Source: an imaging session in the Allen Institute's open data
# In a running mouse, a motionless grating slowly hands visual cortex from one set of inhibitory cells to another

A picture that never moves might be expected to leave the visual cortex quiet after a second or two. In this mouse, the inhibitory neurons of primary visual cortex took twenty seconds to settle, and most became more active along the way. While the animal ran in front of a stationary grating, a small group of interneurons was active for the first ten seconds and then shut down. As it did, nearly half of all the recorded interneurons rose in its place. The next change of grating undid most of this in about a second.

The end state closely resembled the response to a blank screen. Yet the grating had not faded from the circuit, because the same cells distinguished one grating from another more strongly after fifteen seconds than after five. When the mouse stood still, the handover was much weaker and slower, and the two groups pulsed together in time with its licking.

## The circuit and the experiment

Cortical inhibition comes from several families of cells. Parvalbumin (PV) cells inhibit the cell bodies of excitatory neurons, and somatostatin (SST) cells inhibit their dendrites. Cells that make vasoactive intestinal peptide (VIP) mainly inhibit SST cells, which inhibit them in return. SST cells prefer large, high-contrast patterns, whereas VIP cells prefer weak ones and are suppressed by strong ones (Millman et al., 2020, eLife). Layer 1 contains further types.

Here all inhibitory families carried the calcium indicator jGCaMP8s, so they were seen together but cannot be told apart by their label. In one six-month-old male, 832 cell bodies were imaged for an hour at eight depths from 38 to 317 µm, in a column 400 µm wide. Activity is given as ΔF/F, the fractional rise in fluorescence above a cell's baseline.

The mouse was in the first stage of learning to report visual changes. A static grating stayed on the screen continuously and turned through a right angle 250 times. A lick within about a second of a turn earned water, and 15 turns brought water for free. Premature licks postpone the change in this task, so gratings lasted anywhere from 4.5 to 98 s. There were four gratings: vertical and horizontal (by the task's usual convention), and each turned upside down. No grating was shown for 20 s at each end of the session, when the screen was presumably plain grey.

Behaviour fell into three phases. For 20 minutes the mouse mostly stood and licked at regular intervals. For the next 16 it ran and performed well, catching 59 of 65 changes (91%, against about 26% expected from its spontaneous licking). For the last 24 minutes it kept running but caught only 15 of 132.

## 1. Two groups of interneurons trade places as a grating ages

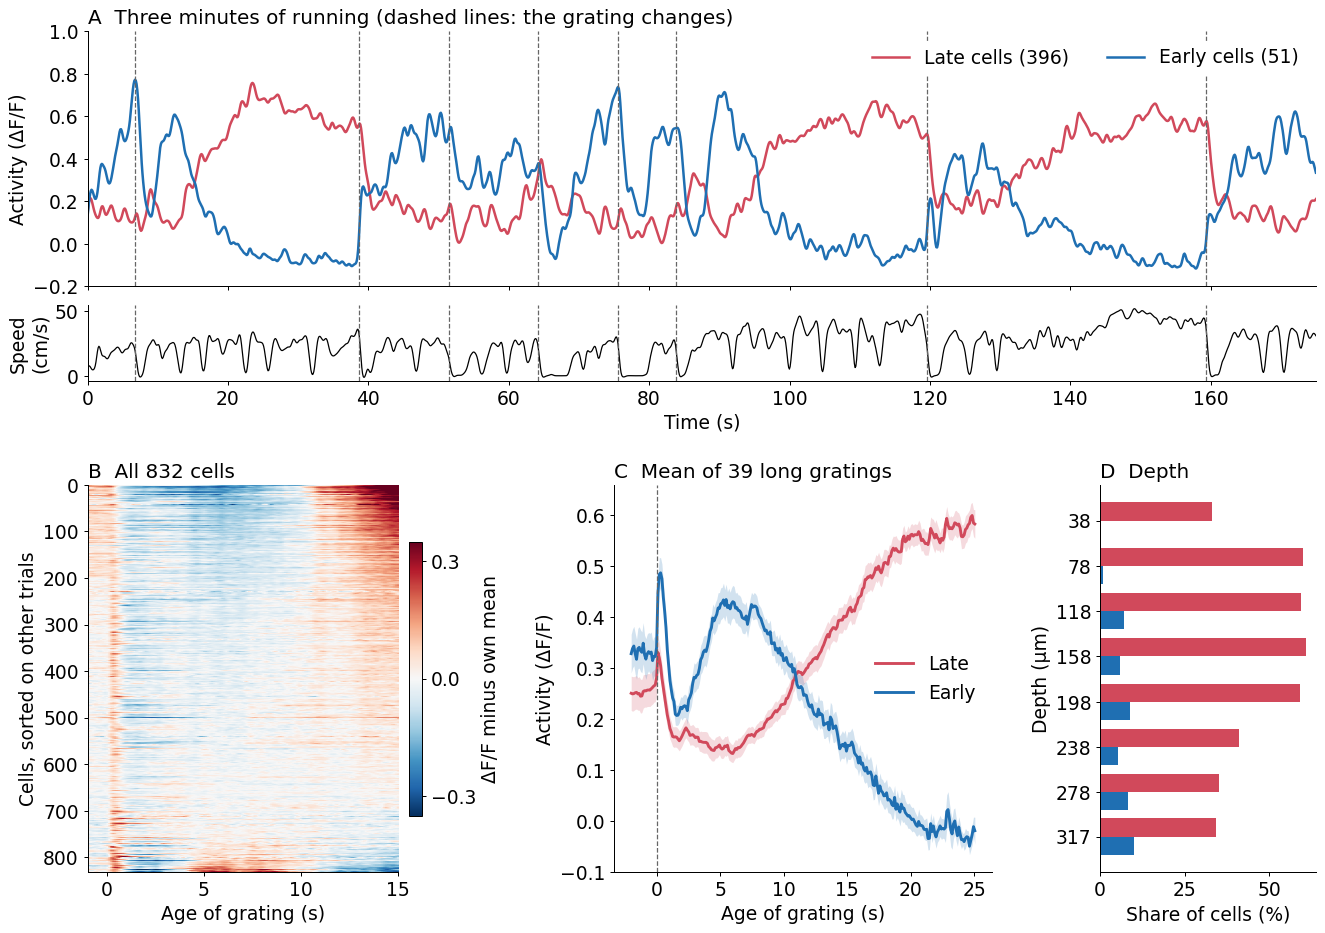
The handover is clearest in the 39 gratings that lasted more than 15 s during the two running phases. Call a grating young at 4–7 s, once the response to the change has passed, and old at 13–25 s. Between these ages, 396 cells (48%) reliably gained more than 0.1 ΔF/F. These "late cells" went from 0.14 to 0.44 on average and levelled off near 0.57 after 20 s. Another 51 cells (6%) lost more than 0.1. These "early cells" went from 0.41 to 0.11 and reached baseline by about 20 s. Mean activity across all interneurons nearly doubled, from 0.15 to 0.29.

The two groups are the ends of a continuum, but each cell kept its place on it. Its rise or fall in half of the gratings predicted that in the other half (correlation 0.96). The groups' average traces crossed about 11 s after a change. On single gratings the transition was gradual, typically taking 8 s. Early cells had a two-part response: a brief burst at the change, a dip near 2 s, and a broad second peak at 5–8 s (panel C).

The groups were intermingled across the column but differed in depth (panel D). Late cells made up 60% of interneurons between 78 and 198 µm, 37% below that, and 33% in the topmost plane. Early cells were nearly absent from the top two planes (1 of 182 cells) and made up 8% below. Deep late cells rose first, reaching half their climb at about 11 s, against 13 s in the upper four planes.

Early cells are probably SST cells, given their depth and their preference for a large, strong pattern. Late cells are too numerous to be VIP cells alone and probably include PV and layer 1 cells. This would fit earlier work with marked cell types: during ten seconds of a drifting grating, most SST cells weaken while VIP and PV cells strengthen (Heintz et al., 2022, Nature Communications). Because SST cells inhibit other interneurons, a decline in a few could release many. Here a similar exchange occurred with no stimulus motion, and it was only about a fifth complete at ten seconds.

## 2. The stimulus sets the pace and resets the circuit

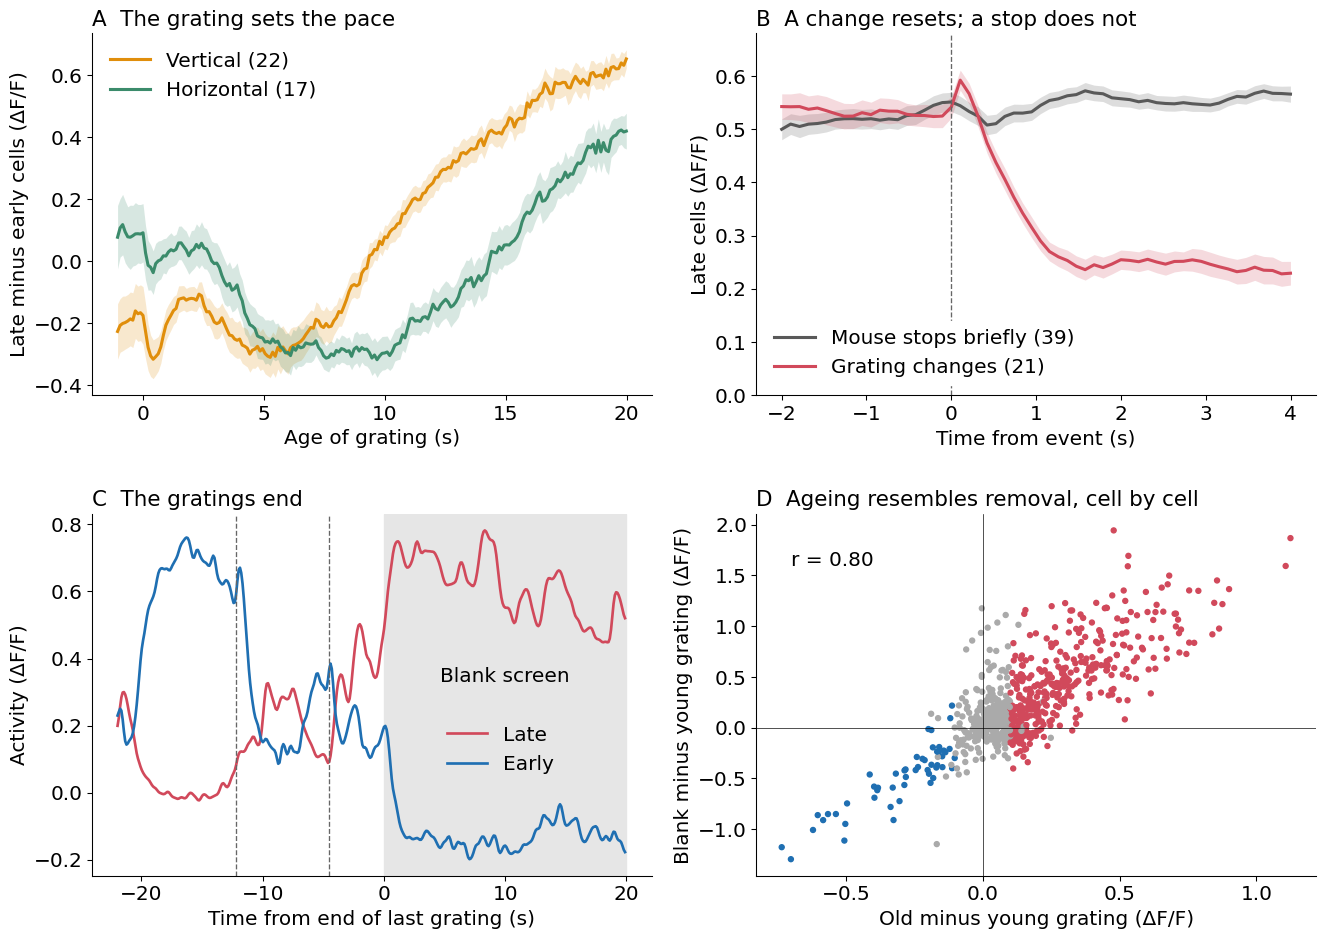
A slow ramp in a thirsty animal could reflect growing expectation of water, or recovery from the last drink. Neither explains this one well. Late cells rose from 0.15 to 0.46 after rewarded changes, and from 0.13 to 0.42 after changes the mouse let pass. The timing did not drift as the mouse lost interest in the task.

The timing did depend on what was on the screen (panel A). The average handover reached its midpoint at 11 s for vertical gratings and 16 s for horizontal ones, at similar running speeds. By 15 s it had passed the midpoint on 19 of 22 vertical gratings but only 5 of 17 horizontal ones. The two orientations were rewarded alike, so a clock for reward has no obvious reason to differ between them.

A new grating reset the circuit quickly (panel B). Late cells fell from 0.53 to 0.25 within two seconds, covering half of that drop in 0.7 s. The mouse usually braked at a change, but braking was not the cause. In 39 spontaneous stops in front of an old grating, typically half a second long, late cells stayed above 0.5. In eight changes that the mouse ran through with little slowing, they still fell. Nor did speed produce the slow rise: late cells at least doubled their activity in every speed band from 5 to over 50 cm/s, with licking excluded.

One plausible mechanism is slow adaptation of the visual drive to early cells, with a rotated grating recruiting fresh inputs. The circuit did keep a trace of particular patterns. Half of the changes brought back the grating that had left the screen about 9 s earlier, and half brought its upside-down twin. At 1–3 s after a return, early cells were 0.08 lower and late cells 0.05 higher than after a twin. This difference faded once the grating had been away for more than 12 s. Returning gratings also seemed to hand over sooner, with late cells 0.09 higher at 12–15 s, though few lasted that long.

## 3. An old grating resembles a blank screen

When the last grating disappeared, the circuit reached in about one second the state that otherwise took twenty (panel C above). Late cells had a head start, having climbed to 0.45 as the mouse broke into a sprint just before. They averaged 0.61 over the blank period, and early cells dropped to −0.13, below their usual baseline. This speed suggests that the slow handover is not a sluggish property of the cells or of the indicator.

The match held cell by cell. The more a cell gained as a grating aged, the more it gained when the grating was removed (correlation 0.80, panel D). The pattern of activity across all cells correlated with the blank-screen pattern at 0.30 for young gratings and 0.86 for gratings older than 20 s.

This rests on one short blank at the end of the session, which could include an afterimage. The blank before the first grating cannot include one, and it gave a weaker version of the same result: 0.18 for young gratings and 0.63 for old ones. The mouse ran slowly then, and late cells averaged only 0.28.

Late cells therefore behave as though a fresh pattern holds them down, and either removing it or waiting lets them up. VIP cells in trained mice are known to ramp up during the grey gaps between familiar images, and further when an image is omitted (Garrett et al., 2020, eLife). A reasonable guess is that those ramps and this much slower one are the same release from suppression.

## 4. The grating's identity grows stronger all the same

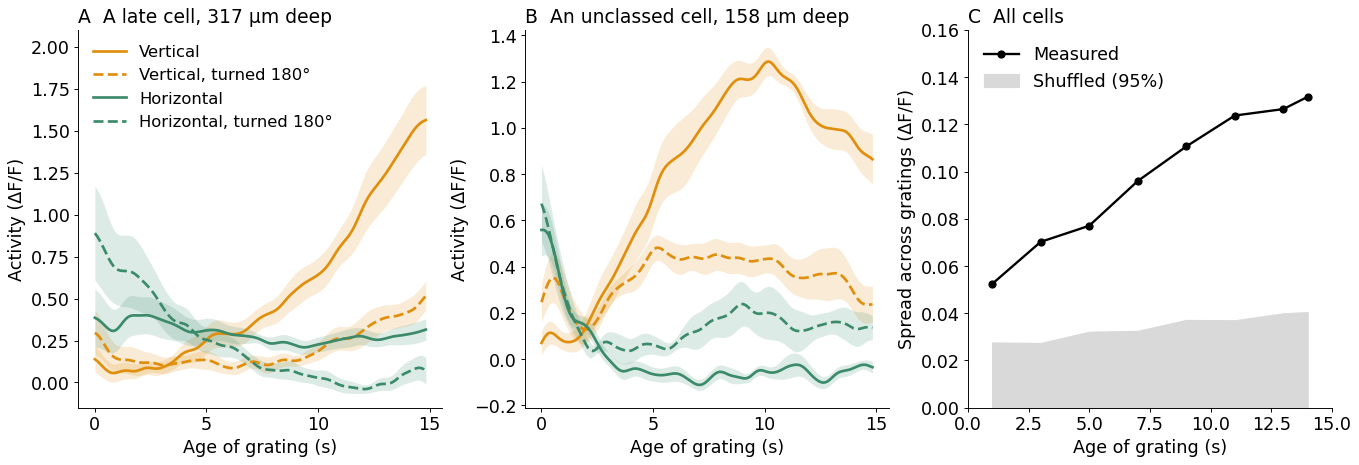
If the grating were simply fading, the four gratings should come to evoke the same activity. The opposite happened. The typical spread of a cell's activity across the four rose from 0.08 ΔF/F at 4–7 s to 0.13 at 12–15 s, where chance would rarely exceed 0.04 (panel C). The number of cells selective enough to be detected in these 39 gratings rose from 145 (17%) to 395 (47%). These figures set aside the shared handover, so they do not merely restate its different timing for the two orientations. The signal was already ample when the grating was young: the population identified 36 of 39 held-out gratings at 4–7 s and 37 at 12–15 s, where chance is about 10. At 17–20 s it still identified 18 of the 19 longest.

Little of this selectivity concerned orientation as such. A grating and its upside-down twin evoked patterns that were 90% as far apart as those evoked by gratings at right angles. Panels A and B show two of the most selective cells, each strongly preferring one vertical grating to the other. Turning a grating upside down presumably swaps its light and dark bars, so these interneurons may report what lies over their own patch of the visual field, long after it arrived. Preferences formed no appreciable gradient across the column. They were also only loosely related to the same cells' preferences in the first half second after a change (correlation 0.30).

Selectivity grew roughly in proportion to mean activity, by about 1.6 times. It doubled in late cells, while early cells kept theirs even as their activity halved. The simplest reading is an increase in gain: a steady input that signals local light and dark persists throughout, and shows more strongly as inhibition from early cells lifts. Gain cannot be the whole story, because preferences also shifted between the two ages (correlation 0.76, allowing for noise).

## 5. Running sharpens the opposition between the two groups

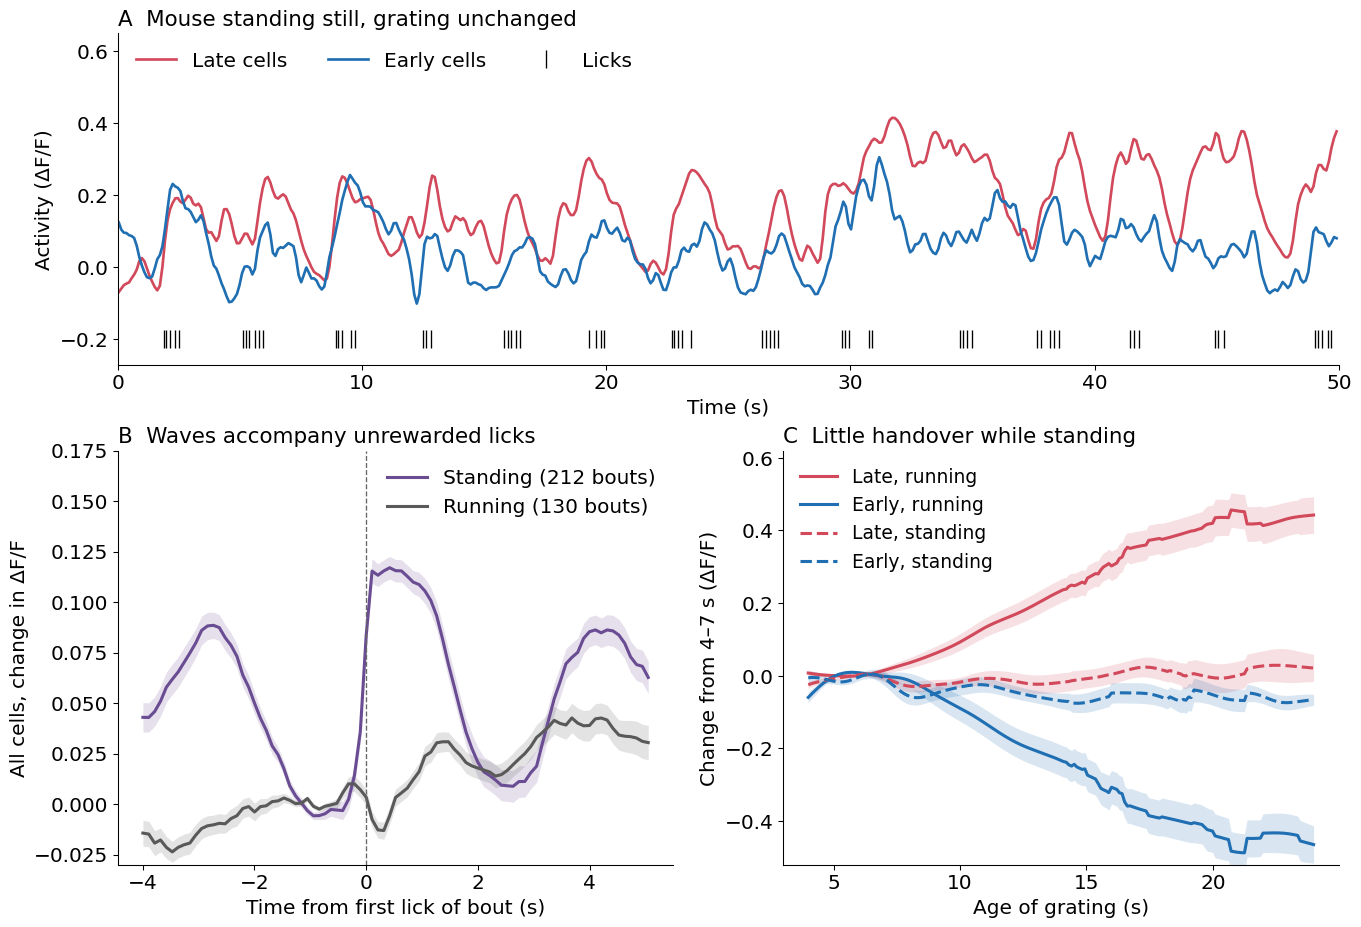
The mouse stood through 20 long gratings, and these produced almost no handover in their first 25 s (panel C). Late cells gained less than 0.01 ΔF/F between young and old gratings, against 0.30 in the running phases. Early cells still declined, but by 0.07 against 0.30. A weak handover emerged later. On ten gratings that could be followed to 30–60 s, late cells had gained 0.09 and early cells had lost 0.09. Standing came mostly in the first 20 minutes and included much licking, so locomotion cannot be fully separated from time in the session or from arousal.

During running, the two groups were near mirror images, with a correlation of −0.91. This remained −0.80 after allowing for the grating's age and identity and for running speed. During standing, the corresponding values were −0.18 and close to zero. Fluctuations lasting a few seconds reversed their relationship, from −0.59 in running to +0.52 while the mouse stood and licked. That positive value was only 0.2 in later rest, and may partly reflect signal from surrounding tissue.

The effect of speed depended on the grating's age. In front of a young grating, going from 5–15 cm/s to over 50 cm/s raised early cells from 0.29 to 0.52 and lowered late cells from 0.23 to 0.08. In front of an old grating, speed made almost no difference to either group. The start of a run was a separate matter: it sometimes lifted late cells by 0.4 or more within three seconds, even on a young grating.

Other work shows that the effect of locomotion on interneurons depends on the stimulus, and that running boosts SST responses to large patterns (Dipoppa et al., 2018, Neuron). A plausible account is that running excites both groups enough for their mutual inhibition to matter. Visual drive then decides which one wins. Correlations alone cannot show that the groups inhibit each other, since a common input of opposite sign would look the same.

## 6. In the standing mouse, inhibition pulses with bouts of licking

While it stood, the mouse tried the spout about every 3.5 s, typically with four licks. Nine in ten unrewarded bouts came with a wave of activity through the whole column (panels A and B above). Across 212 bouts, 763 cells (92%) were reliably activated, at every depth and in both groups. The wave averaged 0.12 ΔF/F and lasted 1.6 s. That is larger than the running mouse's response to turning the entire grating through a right angle (0.08), although nothing on the screen had changed.

The wave began about 0.15 s before the tongue touched the spout, so it is not a response to contact. Licking was also neither sufficient nor necessary for it. In the running mouse, 130 unrewarded bouts produced no net response in their first second, although the accompanying stop may have masked one. During about 100 s of rest without licking, late in the session, fluctuations of nearly the same size continued. Pairs of cells shared these fluctuations at an average correlation of 0.30 whether or not the standing mouse licked, against about 0.1 during running.

A cell's part in the wave was modestly related to its response to a grating change (rank correlation 0.37) and unrelated to its part in the handover (0.03). The wave probably reflects a broad input tied to brief arousals or facial movements, which has little further effect once the animal is running. Interneuron types are known to differ systematically between running and stationary states (Bugeon et al., 2022, Nature). Here the state also changed whether the same cells acted together or in opposition from second to second.

## 7. The response to a change outlasts the mouse's interest in it

Each change evoked a brief burst that began within 0.1 s. It activated 571 cells (69%) and suppressed 77 (9%). It was about twice as large in the deepest plane as near the surface (0.12 against 0.05), which could reflect input ascending from layer 4 or a different mix of cell types.

During the running phases, the burst averaged 0.081 when the mouse earned a reward and 0.078 when it missed. Most misses came late, and they do not seem to have been failures to see. On 81 late changes that drew no lick, the running mouse still slowed briefly, from 36 to 23 cm/s on average. It lost over a quarter of its speed on 58% of them, against 19% at random moments. Probably it was no longer thirsty, and the cortical signal and the braking survived the loss of the lick. The burst did shrink, to 0.04, on 14 changes when the mouse neither ran nor licked.

The handover had no detectable cost for this easy task. The population burst was the same after long and short gratings, although early cells responded twice as strongly after long ones. In its best phase, the mouse caught 22 of 23 changes that followed gratings longer than 15 s, and 37 of 39 that followed shorter ones.

## What remains open

This is one session in one mouse, and the cell types are inferred. The handover is unlikely to be an optical artefact. Intermingled cells moved in opposite directions, and the raw fluorescence of early cells fell by 7% while the tissue around them brightened by 4%. The licking waves are less secure, because the surrounding tissue brightened almost as much as the cells and brain movement cannot be excluded.

No pupil or eye measurements were available. Slow changes in pupil size or gaze could shape both the handover and its dependence on orientation. Excitatory cells were not seen either, and their fate is the most interesting unknown. If the proposed identities are right, SST inhibition leaves their dendrites as a scene grows old and returns within a second when it changes.

